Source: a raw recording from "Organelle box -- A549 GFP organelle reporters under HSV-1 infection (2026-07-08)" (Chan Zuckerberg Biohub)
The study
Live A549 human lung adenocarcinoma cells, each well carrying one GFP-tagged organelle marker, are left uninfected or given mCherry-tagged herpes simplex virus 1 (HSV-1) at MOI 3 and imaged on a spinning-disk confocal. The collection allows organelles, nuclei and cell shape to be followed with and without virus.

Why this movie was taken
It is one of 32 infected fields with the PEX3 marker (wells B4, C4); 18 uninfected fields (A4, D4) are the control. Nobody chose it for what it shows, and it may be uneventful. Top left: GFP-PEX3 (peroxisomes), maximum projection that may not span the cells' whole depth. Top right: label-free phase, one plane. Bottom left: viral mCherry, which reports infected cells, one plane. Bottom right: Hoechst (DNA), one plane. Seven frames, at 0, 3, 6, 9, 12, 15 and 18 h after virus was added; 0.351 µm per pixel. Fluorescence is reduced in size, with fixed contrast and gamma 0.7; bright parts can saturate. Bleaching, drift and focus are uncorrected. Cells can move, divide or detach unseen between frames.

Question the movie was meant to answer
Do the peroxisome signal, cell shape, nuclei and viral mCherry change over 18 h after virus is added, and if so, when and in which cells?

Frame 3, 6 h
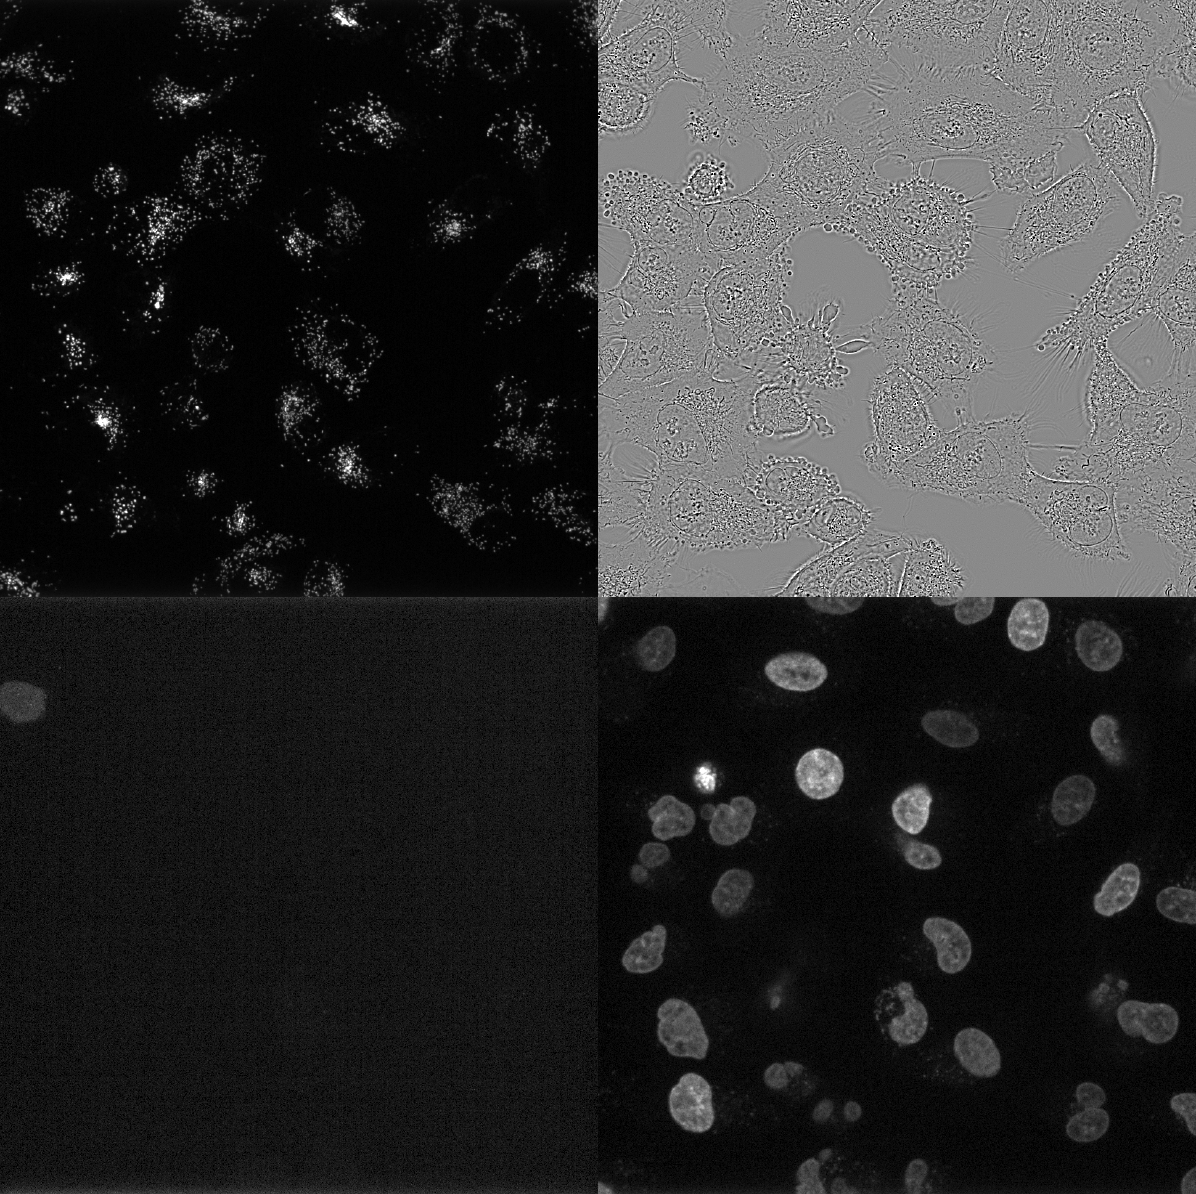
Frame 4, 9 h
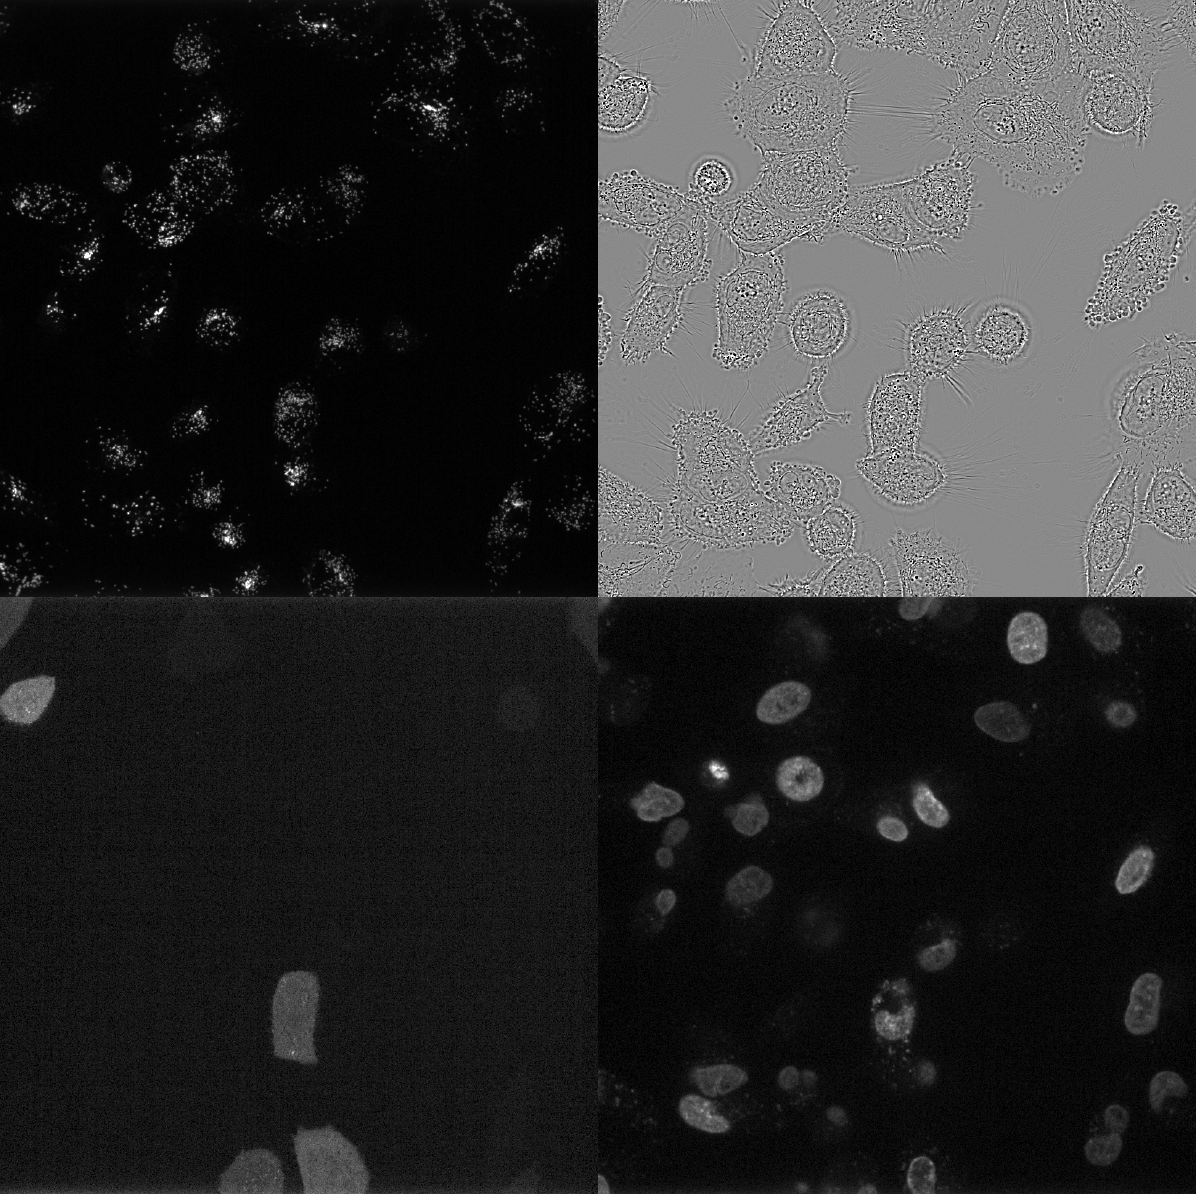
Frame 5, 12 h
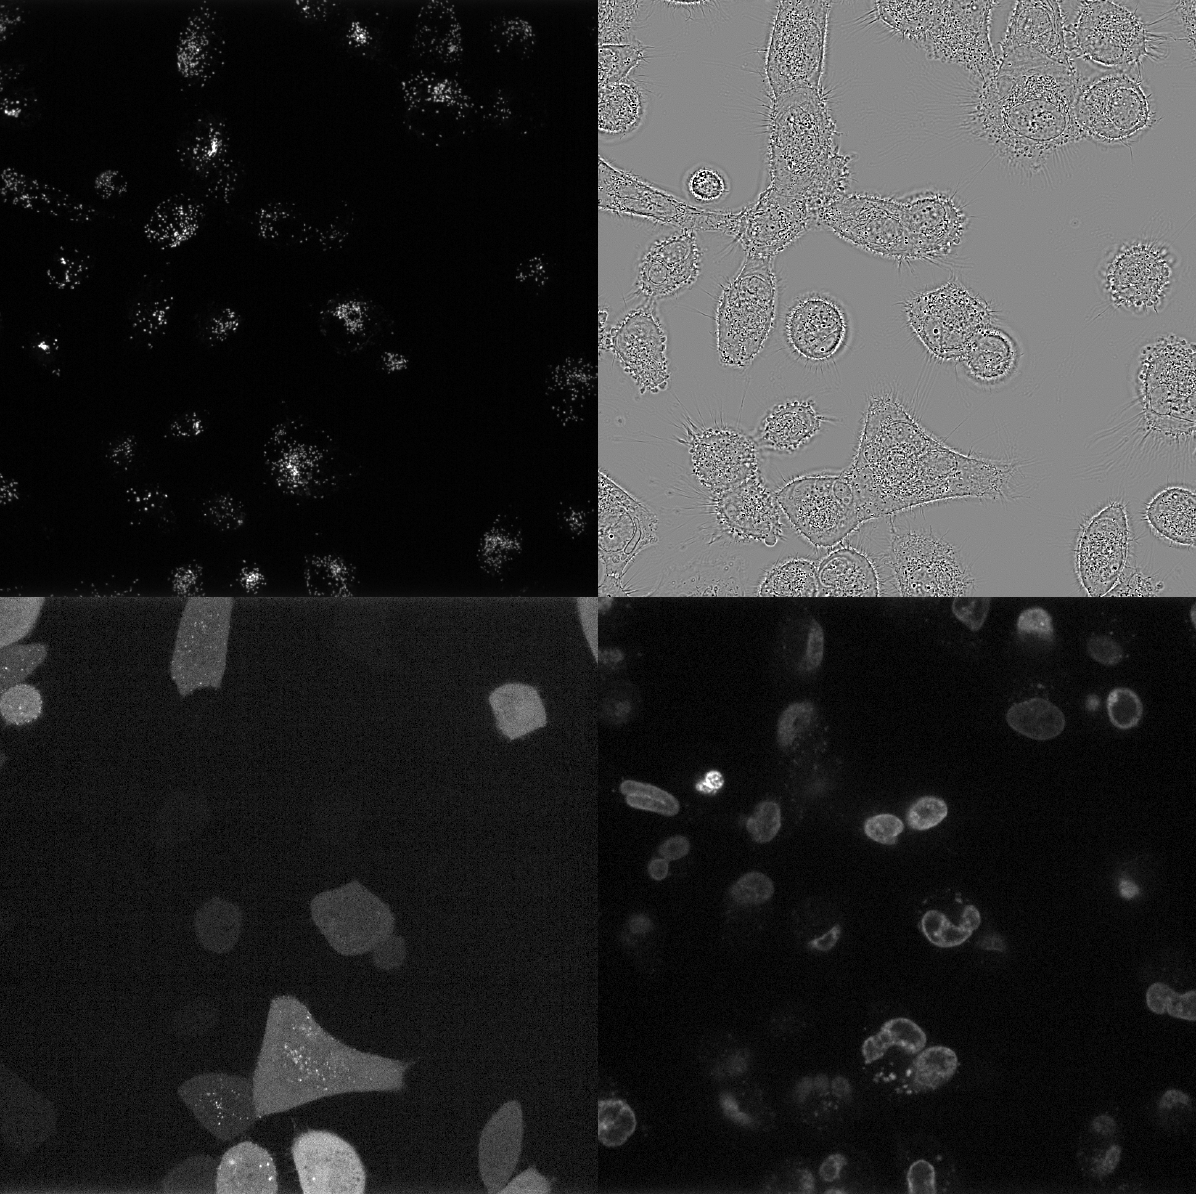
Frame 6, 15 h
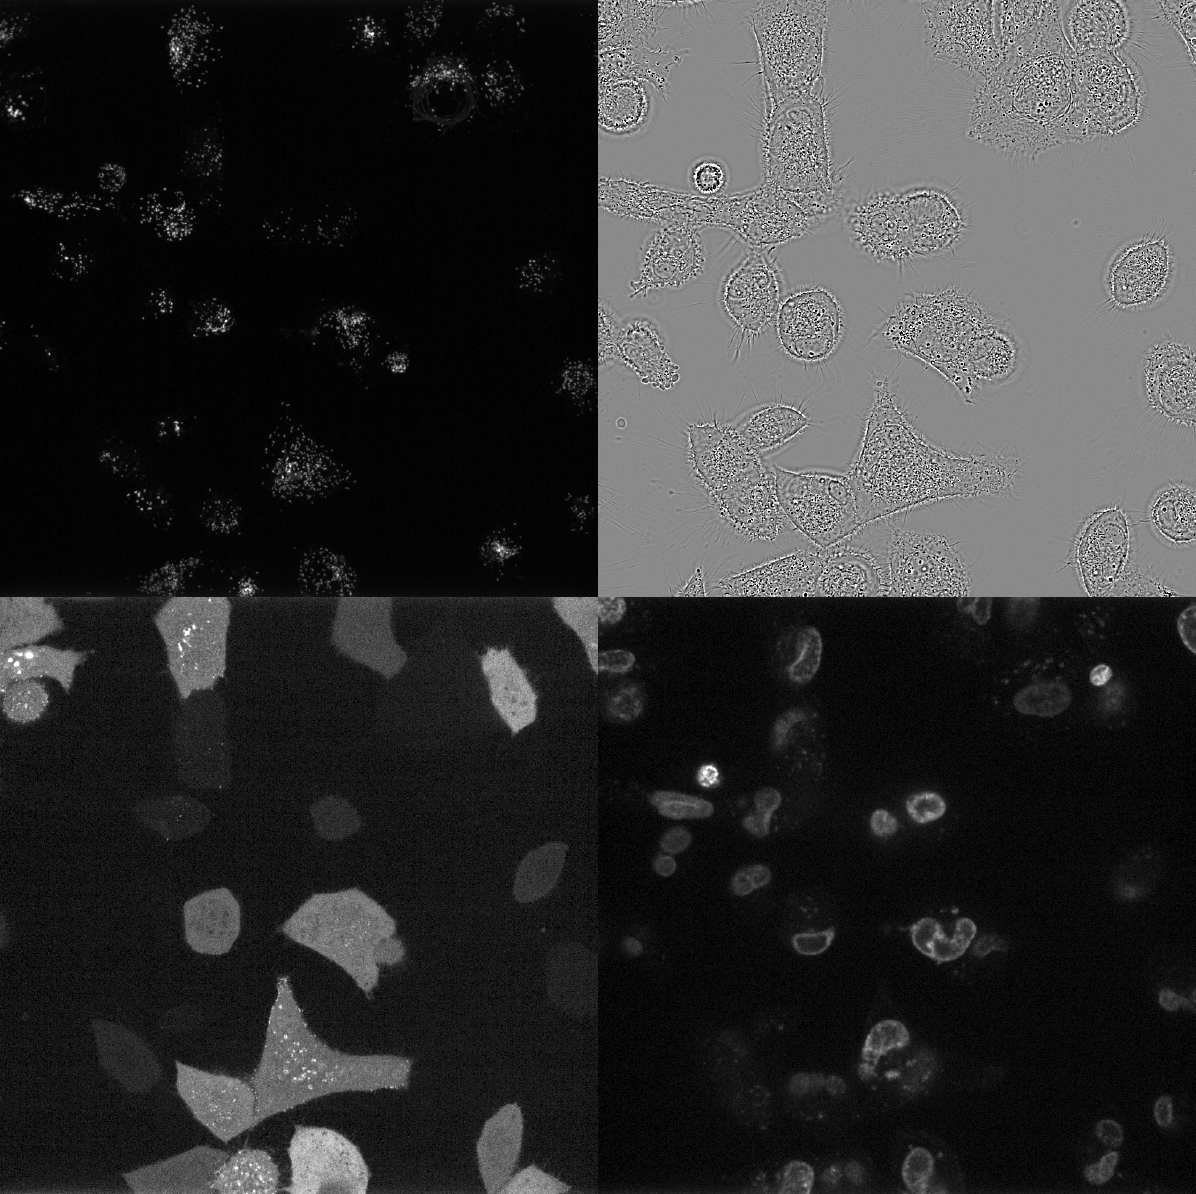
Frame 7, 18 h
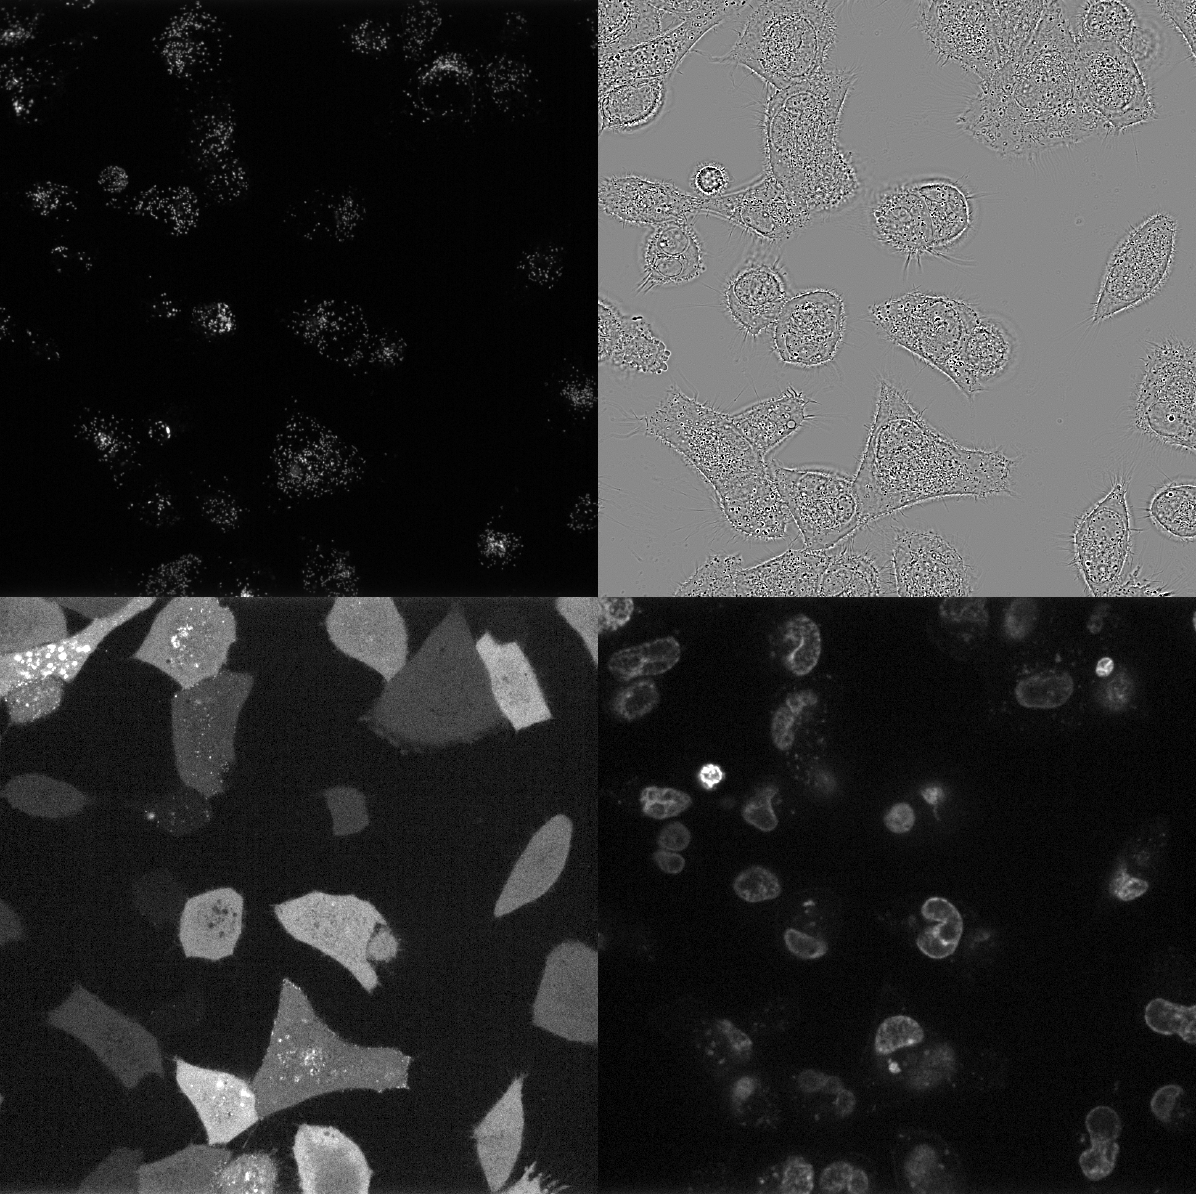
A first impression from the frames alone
GFP-PEX3 signal is lost early and does not recover when cells re-spread. Frames: total PEX3 signal drops about 40% from 6 to 9 h and ends near one third of its start; the three measured infected fields lose 57-64%, uninfected ones change by -8% to +46% (earlier measurements). The drop coincides with contraction rather than with strong mCherry. Cells that flatten again by 15-18 h do not visibly restore the field's signal, which weakens rounding beyond the imaged depth as the sole cause. Knowledge: HSV-1 has been reported to increase peroxisome biogenesis (PMC9366835), and it shuts off host protein synthesis (PMC7925104). Inference: host shutoff of the tagged PEX3, PEX3 turnover or pexophagy could outweigh biogenesis here. A tagged, possibly overexpressed marker need not report peroxisome number.

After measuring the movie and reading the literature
Peroxisome marker fades in virus-treated lung cells
In 3 of 3 filmed fields of lung cells given herpes simplex virus, the glow of a tagged peroxisome protein fell by more than half in 18 hours while 3 of 3 uninfected fields roughly kept or gained theirs, but the films cannot tell lost protein from glow hidden as cells grow taller.

The tests that would settle the cause, GFP and puncta counted in full 3D stacks, a second peroxisome marker and other tagged organelles, could not be run here. What follows is what the projections show.

The tagged peroxisome protein fades in 3 of 3 infected fields and in none of 3 uninfected ones. In this field total GFP-PEX3 is 0.90 of its start at 6 h, 0.53 at 9 h and 0.36 at 18 h; the other infected fields end at 0.38 and 0.45, controls at 0.94, 1.57 and 1.40. Per area covered by cells, infected fields lose 49-53% and controls change by -9 to +7%. The early 6-9 h step, ahead of most viral mCherry, belongs to this field alone; the other two fall most at 9-12 h, when mCherry is widespread.

The claim that flattening cells do not recover is too broad. One pair that becomes a triangular area keeps 56% of its 6 h GFP from 9 h on, while its dots rise from 92 to 156. A second pair falls to a blurred 36 units at 15 h and returns to 132, still 31% of its 6 h value, with fewer dots than before (92 against 172). A cell at the top edge nearly doubles its GFP between 9 and 18 h. So two of three followed units regain some signal, which favours geometry, and both pairs with a 6 h value end well below it, which favours real loss.

Dimming, more than disappearance, describes the fields. Dots per covered area at 18 h are within 6% of 0 h in all infected fields, although controls gain 35-44%, and median dot contrast falls 41-47% against 19-25% in controls.

The maximum projection could have produced part of this. Simulated lateral crowding removes only 8-14% of summed GFP at realistic compaction, but light lost above the imaged depth was not modelled. Bleaching contributes: controls dim, and one apparently dead cell lost 29%.

My best reading is mixed: some real decline of GFP-PEX3 per cell, perhaps protein not replaced after host shutoff, plus hidden signal in taller cells. Shutoff was shown by others in fibroblasts and is untested here. GFP does not follow mCherry across 7-10 cells per field.

The record reports no result. The nearest paper opened says HSV-1 raises peroxisome number; what remains new is a falling marker intensity, of uncertain cause.

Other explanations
1. Purely geometric (height beyond the projected depth, blur, overlap), about 25%: for, contraction timing, and 2 of 3 followed units regaining GFP; against, the triangle stays at 56% after spreading, GFP per covered area stays halved, modelled lateral overlap is too small. Axial loss was not modelled.
2. Bleaching or fade without replacement as the main cause, about 10%: for, control puncta also dim 19-25%, and a condensed, round, apparently dead cell went from 56 to 40 units (-29%, one cell, noisy); against, it does not give a 41% step in one interval.
3. Pexophagy or virus-driven peroxisome destruction, about 7%: for, infected puncta per area miss the 35-44% rise of controls, and one of two followed pairs ends with 92 puncta against 172; against, puncta per area at 18 h equal those at 0 h within 6%, and the other pair ends with more (156 against 124). No autophagy readout.
4. Cell loss as main cause, about 3%: for, segmented nuclei 32 to 25 in main, undercounted because nuclei leave the Hoechst plane; against, GFP per covered area halves.

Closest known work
Nearest opened: PMC9366835 (passages read), an HCMV paper stating that HSV-1 increases peroxisome biogenesis and that the authors earlier showed peroxisome numbers rise in HSV-1 infection. Same: HSV-1 and peroxisomes. Differs: number, not tagged-PEX3 intensity. What is left as new is only the fall of a GFP-PEX3 marker's projected intensity in A549 cells. Puncta per covered area here did not rise above 0 h and lagged controls, so a rise in number is not reproduced, though overlap hides puncta. The original report was searched for and not found.
PMC7925104 (abstract and introduction passages read): vhs removes about 30% of cellular mRNA per hour and host transcription falls to 10-20% in the first 8 h in fibroblasts. Suits non-replacement; no PEX3 claim read.
PMC7539533 (passages read) and PMC7273502 (passage read): HSV-1 proteomes; the returned text gave no PEX3 result; supplementary protein tables were not readable.
PMC5320731 (passages read): VP16 blocks peroxisomal MAVS signalling; no peroxisome loss in what was read.
PMC9262197 (passages read): organelle remodelling in HSV-1-infected U2OS; no peroxisome passage returned.
Not opened, abstracts only: PMC7251213 (HIV-1 Vpu depletes peroxisomes), PMC8874546 (flavivirus capsid and PEX19).

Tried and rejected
Saturation, global defocus and detection threshold as causes. Lateral overlap as sole cause; axial loss could not be tested. Pixel-binned GFP was higher, not lower, in bright-mCherry pixels; low bins include cell-free halo, so the test was discarded. The per-cell mCherry test found no correlation. My earlier draft leaned on one pair whose dots rose and left out the top-edge cell that regained GFP and the second pair whose dots ended lower; both are now included. A suspected straight cut in the 15 h GFP near x=220 falls over several pixels at the cell's edge in phase and was not taken as a splice. Concentric rings round one cell at 15 h are a visible projection or motion artefact and were not interpreted. Automatic nuclear counts are unreliable late.

